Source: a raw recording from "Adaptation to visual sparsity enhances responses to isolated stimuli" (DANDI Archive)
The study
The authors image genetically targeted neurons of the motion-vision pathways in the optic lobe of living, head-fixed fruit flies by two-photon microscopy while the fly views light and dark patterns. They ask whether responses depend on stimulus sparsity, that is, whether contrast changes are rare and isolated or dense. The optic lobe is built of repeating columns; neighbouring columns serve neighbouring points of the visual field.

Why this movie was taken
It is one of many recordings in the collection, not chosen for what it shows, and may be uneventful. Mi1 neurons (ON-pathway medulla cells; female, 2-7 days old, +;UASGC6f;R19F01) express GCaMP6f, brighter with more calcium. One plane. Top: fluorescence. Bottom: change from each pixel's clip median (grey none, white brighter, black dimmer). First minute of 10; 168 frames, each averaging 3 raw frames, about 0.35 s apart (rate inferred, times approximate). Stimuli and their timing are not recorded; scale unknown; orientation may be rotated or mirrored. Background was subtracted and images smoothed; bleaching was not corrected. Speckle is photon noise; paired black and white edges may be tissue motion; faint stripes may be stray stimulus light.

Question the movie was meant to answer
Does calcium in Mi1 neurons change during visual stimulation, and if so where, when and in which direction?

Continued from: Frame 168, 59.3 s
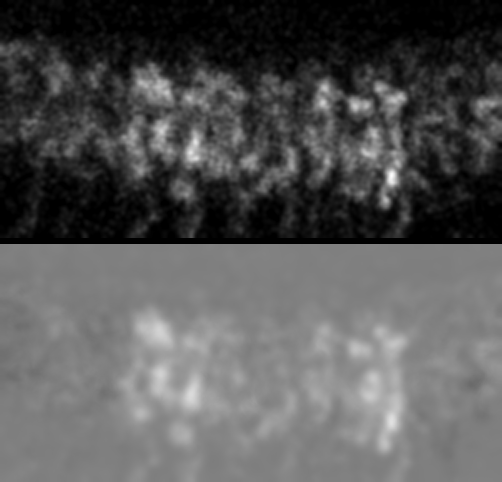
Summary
Mi1 cells, one per medulla column, report local light in the ON pathway. From other work, brightening silences L1, lifts its glutamate inhibition and lets calcium enter Mi1, which excites T4; darkening does the reverse, and GABA-gated channels also shape the response (PMC6845231).

Here, calcium rose across nearly the whole row at 3.2 s and then cycled every 2.0 s: seven shared peaks to 15.3 s, with equally deep, synchronous dips between them. After a long, deeper low from 17 s, columns recovered one by one (19.9-22.0 s). Four strong shared rises followed, peaking near 24, 36, 45 and 53 s, with shared lows near 29, 41.5 and 48 s. A calcium peak crossed the row within each: far to near at 25.6-26.6 s, near to far at 37.3-38.0 and 44.4-45.8 s, and far to near at 54.0-55.4 s. Before these rises and at the end, single columns and blocks rose and fell separately. The dips suggest that Mi1 keeps calcium that inhibition can lower, as when L1 is activated artificially (PMC6079023).

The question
Largely yes. Mi1 calcium changes in both directions: up at 3.2, 24, 36, 45 and 53 s, and down in each 2 s dip and at 17, 29, 41.5 and 48 s. Changes occur in the layered arbors, compact varicosities and sometimes neurites, in single columns, blocks or the whole row. Two other flies filmed over the same first minute (one also carrying Chrimson) show the same cycles and shared rises within about a second, while a clip from later in another fly's recording does not. The main changes are therefore driven by the stimulus programme, not by this fly's state, defocus or bleaching. Tissue jitter is small, and the forked processes of the first frames can be recognised again at 3.6 s. Which light change caused each event, and any effect of sparsity, cannot be read without stimulus records. The local mosaics could still include spontaneous activity.

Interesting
1. Activity changes from regular 2 s cycles to strong, patchy rises after a long low from 17 s. This is probably a switch from full-field flicker to another stimulus epoch, since other flies switch at about the same time. I am confident of the switch, less so of the stimulus. Test: align with stimulus logs, and repeat in darkness.

2. Peaks cross the row in about 0.7 s (near 26 and 37.5 s) or 1.3 s (near 45 and 54.5 s), once in each direction at each speed. This fits bright patterns moving both ways across the visual field. I am confident of the order, fairly confident of motion. Test: map each column's receptive field, then compare moving edges with shuffled flashes.

3. Neurite-side varicosities rise before the rest of their columns at 42.2-43.0 s and again before 58.9 s. Calcium entry may differ among compartments, or separate cells may overlap. I have low confidence. Test: image single labelled Mi1 cells quickly at several depths, with a calcium-insensitive reference.

